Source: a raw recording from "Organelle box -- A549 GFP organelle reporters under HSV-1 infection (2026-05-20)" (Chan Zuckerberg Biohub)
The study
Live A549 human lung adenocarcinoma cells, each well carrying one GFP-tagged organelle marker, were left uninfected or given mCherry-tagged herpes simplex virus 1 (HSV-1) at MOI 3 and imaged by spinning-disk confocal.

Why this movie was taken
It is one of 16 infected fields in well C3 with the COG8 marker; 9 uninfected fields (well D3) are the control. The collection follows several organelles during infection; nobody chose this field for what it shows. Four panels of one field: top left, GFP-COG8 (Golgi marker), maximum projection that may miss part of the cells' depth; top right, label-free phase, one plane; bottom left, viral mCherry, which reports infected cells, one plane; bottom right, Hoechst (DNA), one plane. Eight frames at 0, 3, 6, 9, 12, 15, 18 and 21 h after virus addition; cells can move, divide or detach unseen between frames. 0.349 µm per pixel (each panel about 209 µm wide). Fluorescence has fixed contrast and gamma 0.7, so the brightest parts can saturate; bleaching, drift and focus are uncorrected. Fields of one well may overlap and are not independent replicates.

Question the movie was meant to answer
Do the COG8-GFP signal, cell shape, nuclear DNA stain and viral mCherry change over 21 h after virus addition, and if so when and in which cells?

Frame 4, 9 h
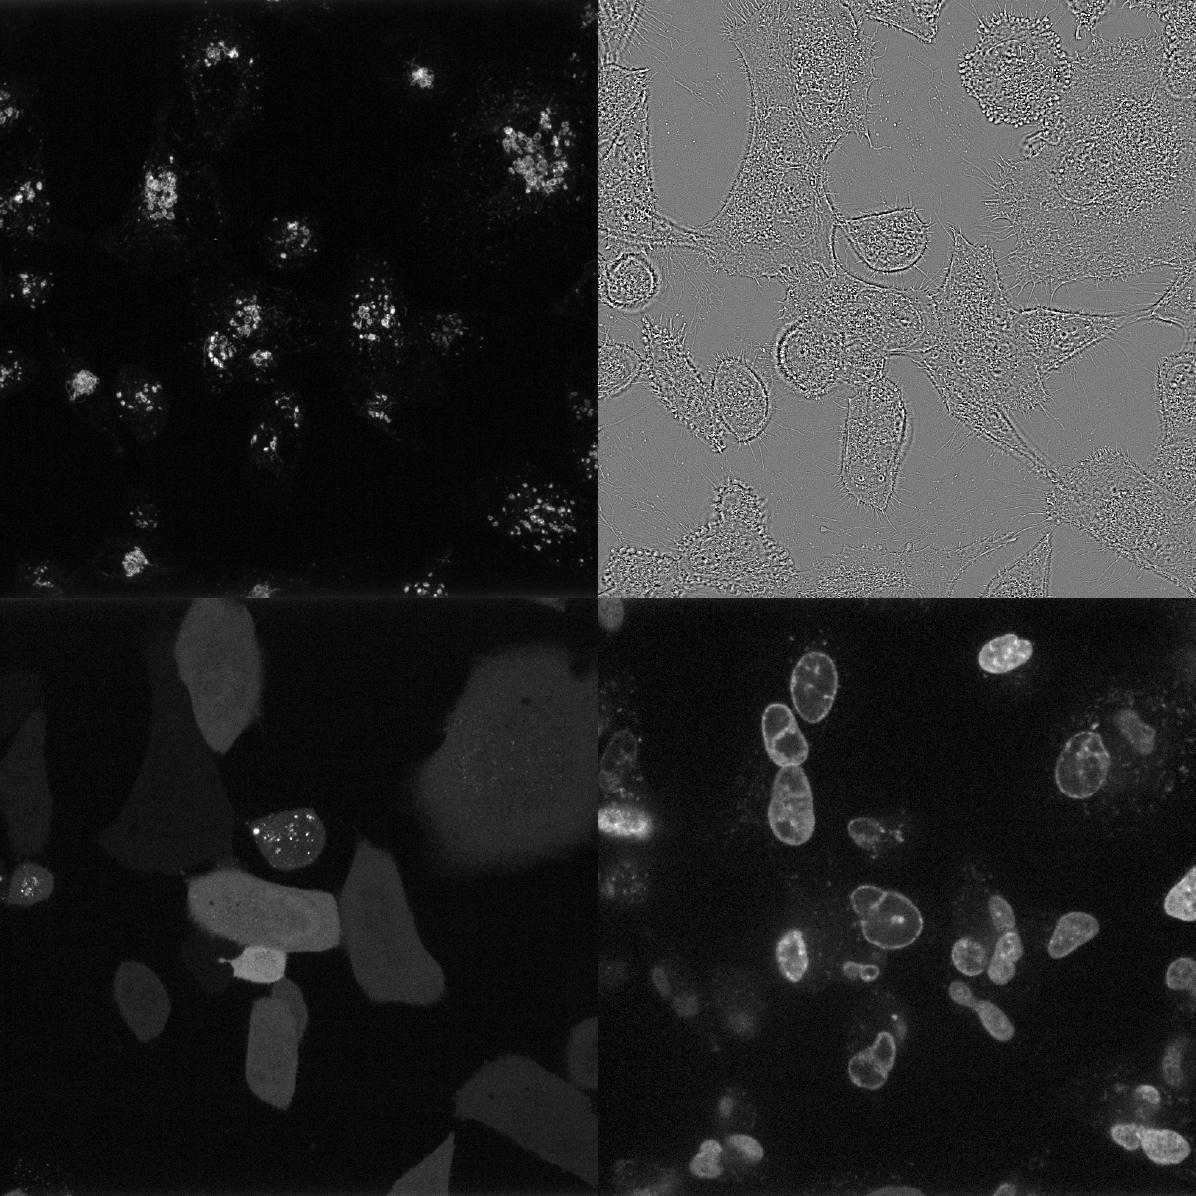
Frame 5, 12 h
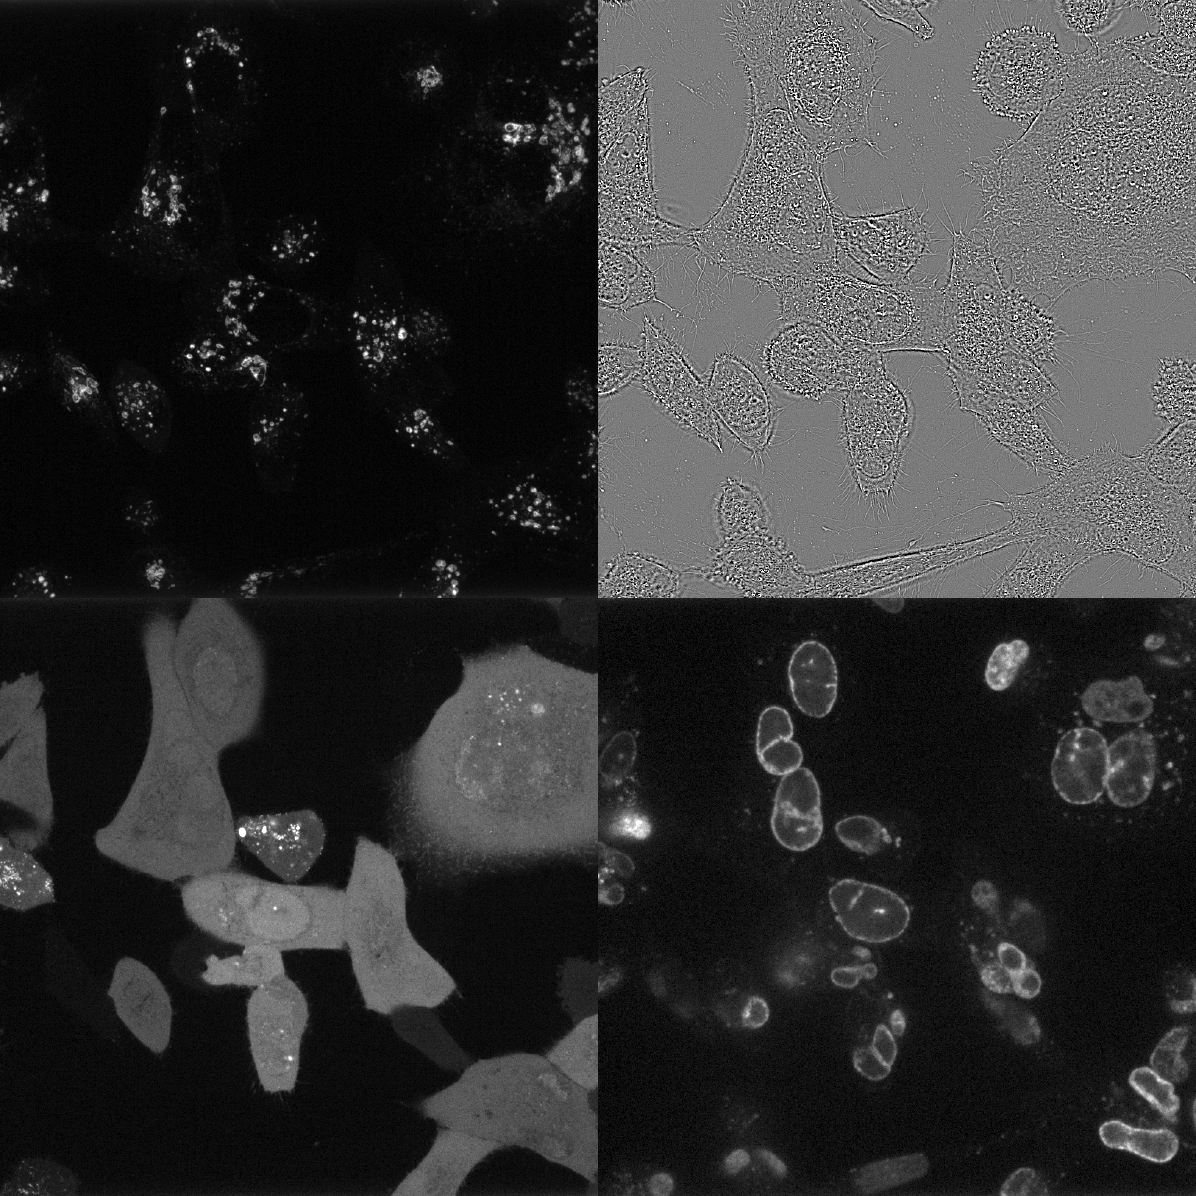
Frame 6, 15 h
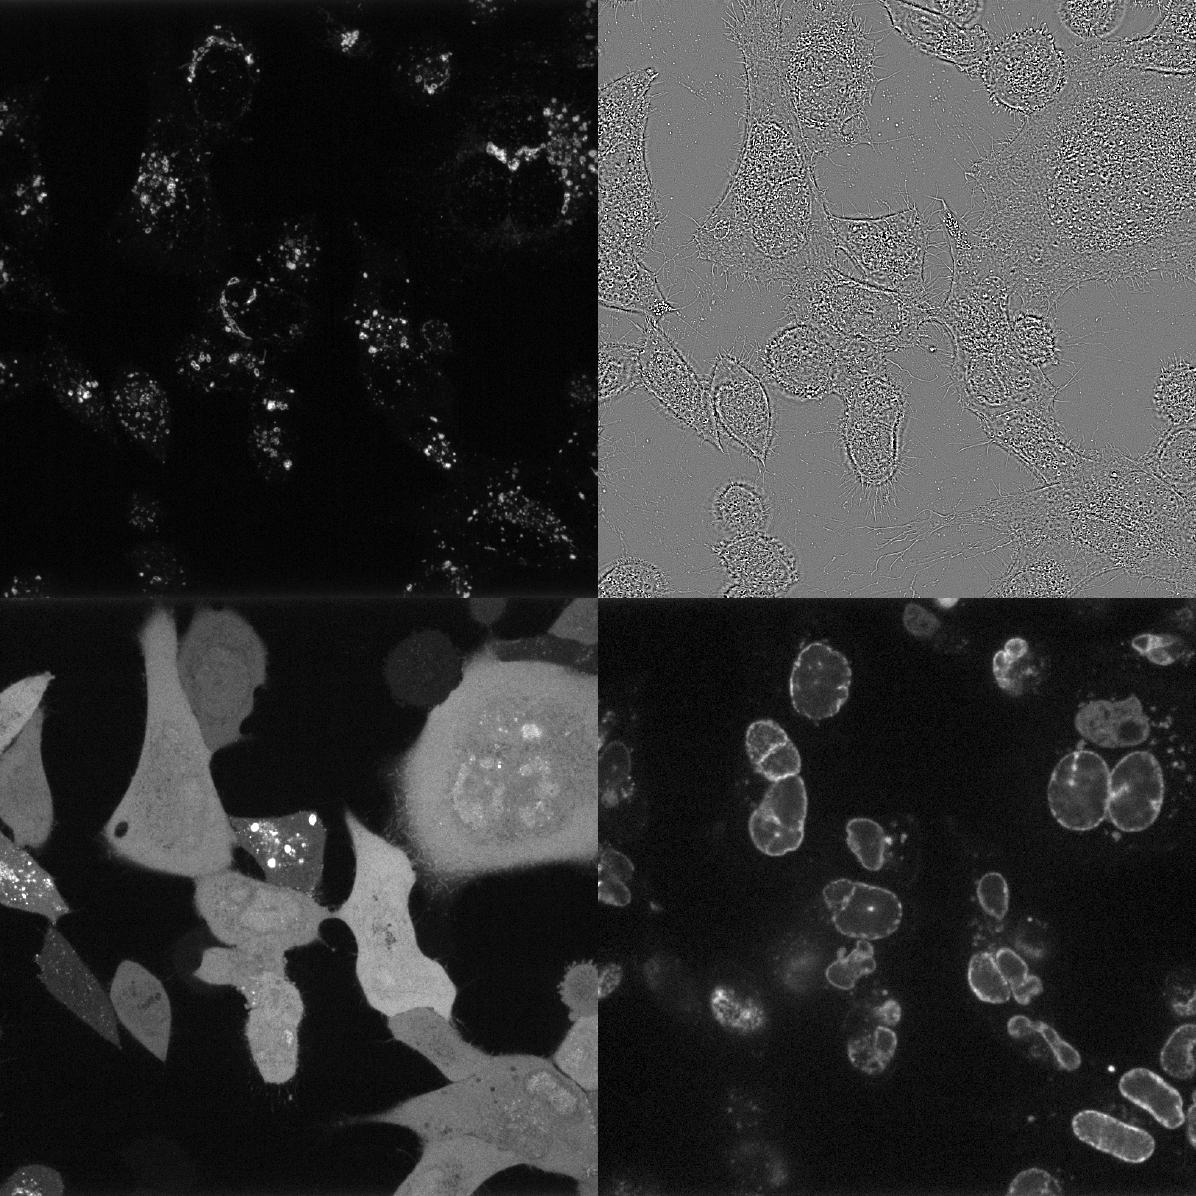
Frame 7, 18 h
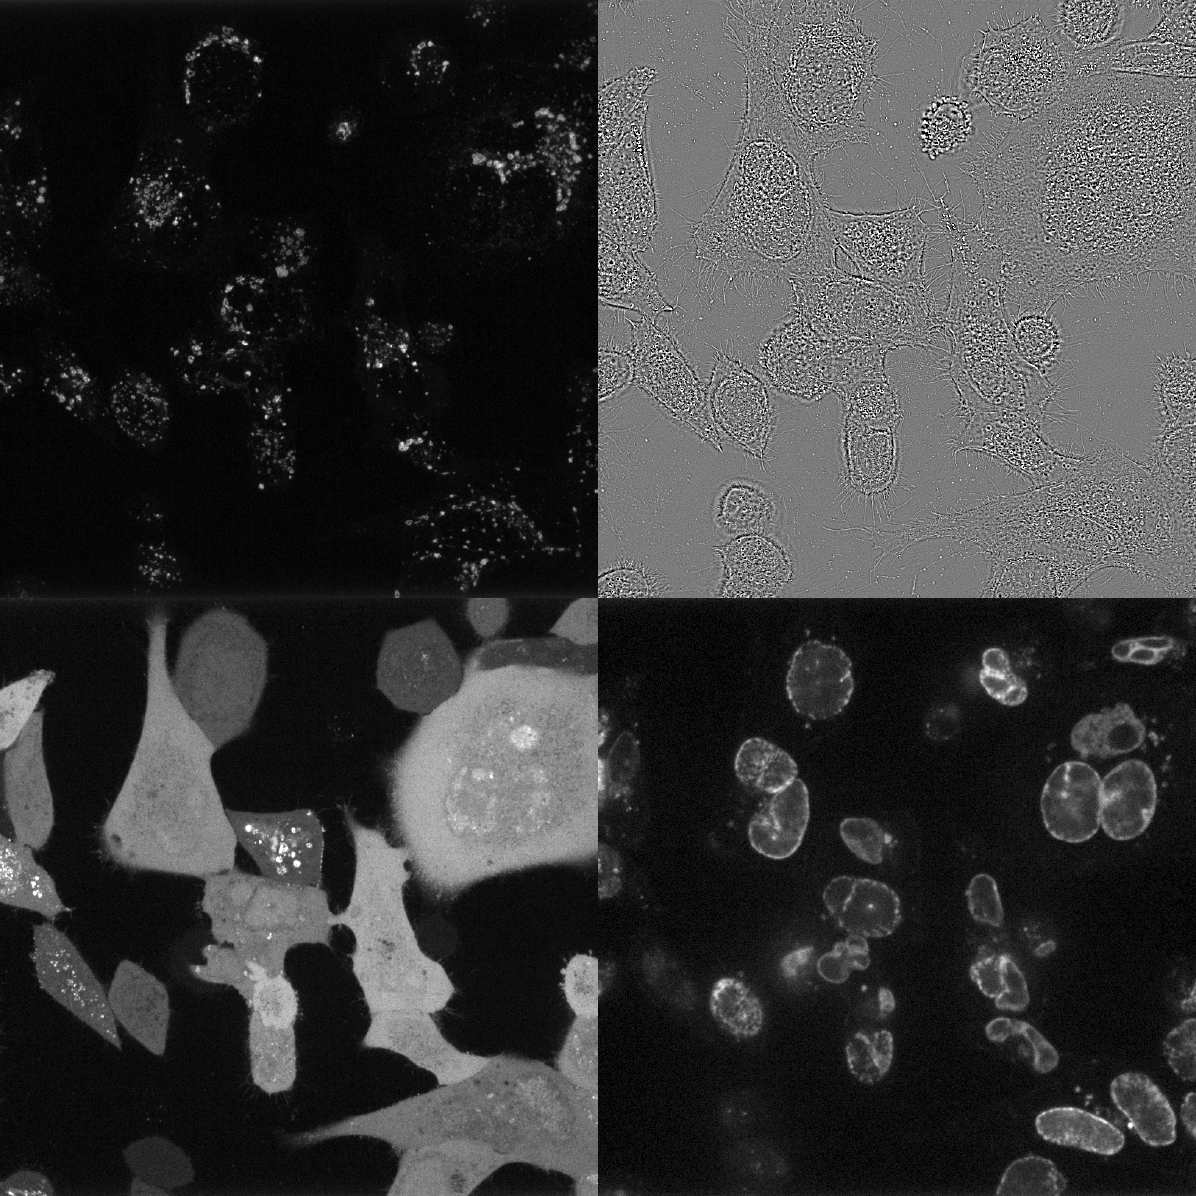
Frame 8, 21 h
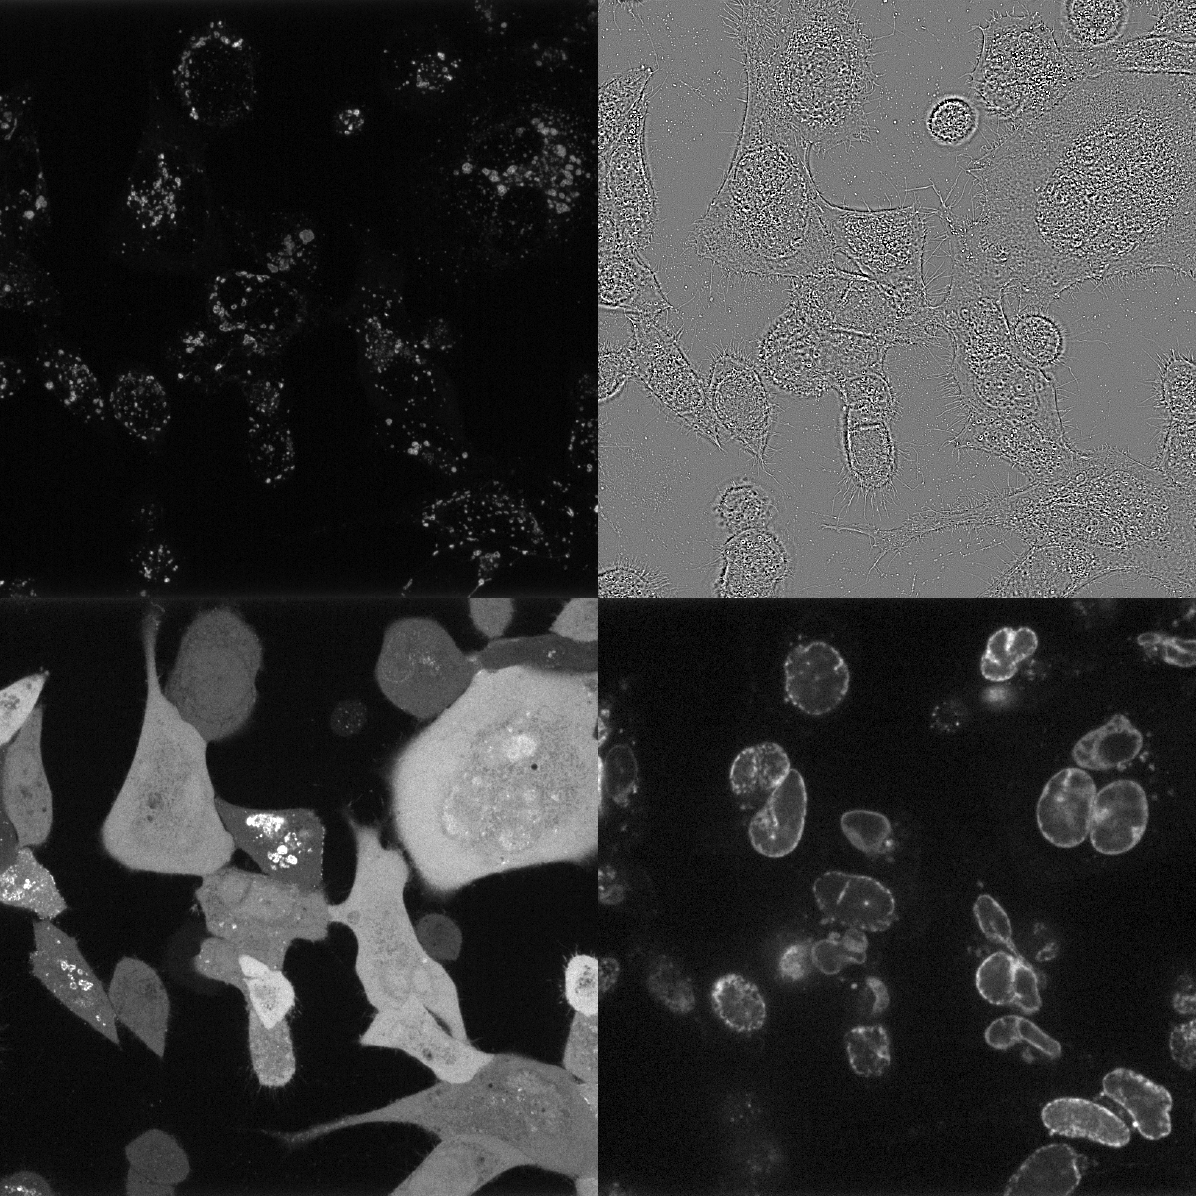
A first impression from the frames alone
A single mCherry domain grows steadily inside a hole in a third DNA body. Seen: one mCherry patch fills a Hoechst-poor hole and grows from about 13 to 26, 50 and 60 µm² between 12 and 21 h. The remaining DNA becomes a sharper rim. The paired nuclei of the same cell instead carry several small patches. Known: HSV-1 replication compartments expand and push host chromatin aside. Inference: an extra nucleus or micronucleus-like body may host one dominant compartment, possibly from few founding genomes, while the paired nuclei hold several. It could also be the nucleus of an overlapping neighbour, or a cytoplasmic inclusion indenting a nucleus.

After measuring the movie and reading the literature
One virus-signal-filled cavity grows in an extra nucleus
In one giant herpes-infected cell, an extra full-sized nucleus contains a single DNA-poor cavity that fills with viral red signal and grows from about 4 to 10 µm across in nine hours; this looks like a viral replication compartment, but no label confirms that.

What cannot be tested comes first: there is no viral-DNA, ICP8, lamin or membrane label, mCherry and Hoechst are single planes, and the mCherry construct is unnamed. So the compartment's identity, its envelope and the number of founding genomes are untested.

What is seen, in 1 of 1 third body and 4 of 4 frames: one Hoechst-poor hole fills with mCherry and grows. The patch is 15, 30, 61 and 83 µm² and the hole 26, 48, 71 and 100 µm² at 12, 15, 18 and 21 h. The reader's areas agree, except that 60 µm² at 21 h is low. The nucleus stays at 419-390 µm². mCherry in the hole is 1.8-fold over cytoplasm at 12 h and 1.4-fold at 21 h, so it is not plain cytoplasm. Its integrated excess plateaus at 18-21 h. The pair carries several patches in most frames.

Could the data handling make this? The projection affects only GFP, which is not used for the measurement. There is no averaging over frames; saturation is negligible. A changing focal plane could alter one slice, but constant nuclear area with fourfold hole growth makes that unlikely.

The best reading is an expanding replication compartment, about 65%. The nearest opened paper, PMC6832731, shows and plots growing foci that push host DNA to the rim; PMC6546242 reviews growth and size differences. Against it: at 12 h the hole is within the uninfected hole range (maximum 46 µm² of 363 detections), so it may have started as a nucleolus; and bright inclusions beside nuclei occur elsewhere. Only its 18-21 h size is outside that range.

The micronucleus idea fails on size. The body is probably a neighbour's nucleus: the giant shows two nuclei at 0-6 h, and the neighbour's place is empty at 9 h. This is inference across 3 h gaps. Against it, the neighbour's nucleus was 211-277 µm² and the third body is about 410 µm²; and mCherry dips about 10% beside the body at 18-21 h, although without a sharp edge. Fusion and close overlap both remain open.

The third nucleus has less DNA at its rim at 12-18 h (1.09-1.26) than the pair (1.43-2.21), but a first measurement showed no difference at 12 h, and many infected nuclei also lack a rim (medians 0.85-0.95 at 15-18 h). I therefore lower the late-nucleus reading to 15%.

'Few founding genomes' is not supported: PMC5161387 makes it plausible, but about seven puncta at 12 h and unseen planes prevent counting. The exact pattern recurs in 0 of 3 other infected fields, and matching patches in 1 of 3. What is left as new is one cell with nuclei that may be out of step. It is a clear single-cell illustration of a known process.

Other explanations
1. Nucleolus that takes up mCherry and swells (about 15%). For: at 12 h the hole has nucleolar size. Against: by 21 h it is twice the largest of 363 uninfected hole detections; most enclosed holes in infected cells are not mCherry-filled.
2. Cytoplasmic inclusion or vesicle indenting the nucleus (about 15%). For: bright round mCherry bodies lie beside nuclei in other cells. Against: unbroken Hoechst rim in 4 of 4 frames; only 1.4-1.8x cytoplasm, unlike those much brighter balls.
3. Plain cytoplasmic invagination or volume exclusion: disfavoured, patch brighter than cytoplasm.
4. Focus shift (<5%): body area 419 to 390 µm² while the hole rises fourfold. Single plane, so a small contribution remains possible.
5. Separate overlapping neighbour: about 35%, concerns location only.
6. Micronucleus: rejected on size (about 410 µm²).
7. Few founding genomes: not testable; the puncta at 12 h and unseen planes prevent counting.

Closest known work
Nearest, PMC6832731 (opened): EYFP-ICP4 HSV-1 with Hoechst in Vero cells; small foci coalesce and grow, chromatin moves to the periphery, Fig 1B plots number and area of foci by its caption. Same: growing DNA-poor viral domain. Differs: known compartment marker, from 2-9 h, ordinary cells. Left as new: only the apparent different timing of nuclei in one multinucleate cell, n=1.
PMC6546242 (opened): review; compartments grow, coalesce and differ in size within one cell.
PMC5161387 (opened): mCherry-expressing HSV-1; fewer than about 10 genomes start replication per cell, and one parental genome per compartment is cited. Makes the founder idea plausible, does not test it here.
PMC6522219, PMC5378911 (not opened, abstracts): compartment composition; chromatin marginalisation.
No matching report of unsynchronised nuclei within HSV-1 syncytia in three searches.

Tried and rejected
Whole-mask segmentation merged the third body with the pair at 12 and 21 h. A first watershed failed at 18 h, and its rim/inner values (third 0.90, pair 0.91 and 0.79 at 12 h) showed no lag; that rim band included touching borders and blurred edges. The corrected band with clean outlines does show a difference, so the lag depends on the method at 12 h. Automated mCherry-filled-hole scan recovers the target in 4 of 4 frames, but most other hits are aggregates or weak patches. Other DNA-poor spots inside the body are not mCherry-rich (about 1.0x against 1.6-2.0x). Stage drift of up to 18 px at 3-6 h is too small to explain loss of the neighbour.

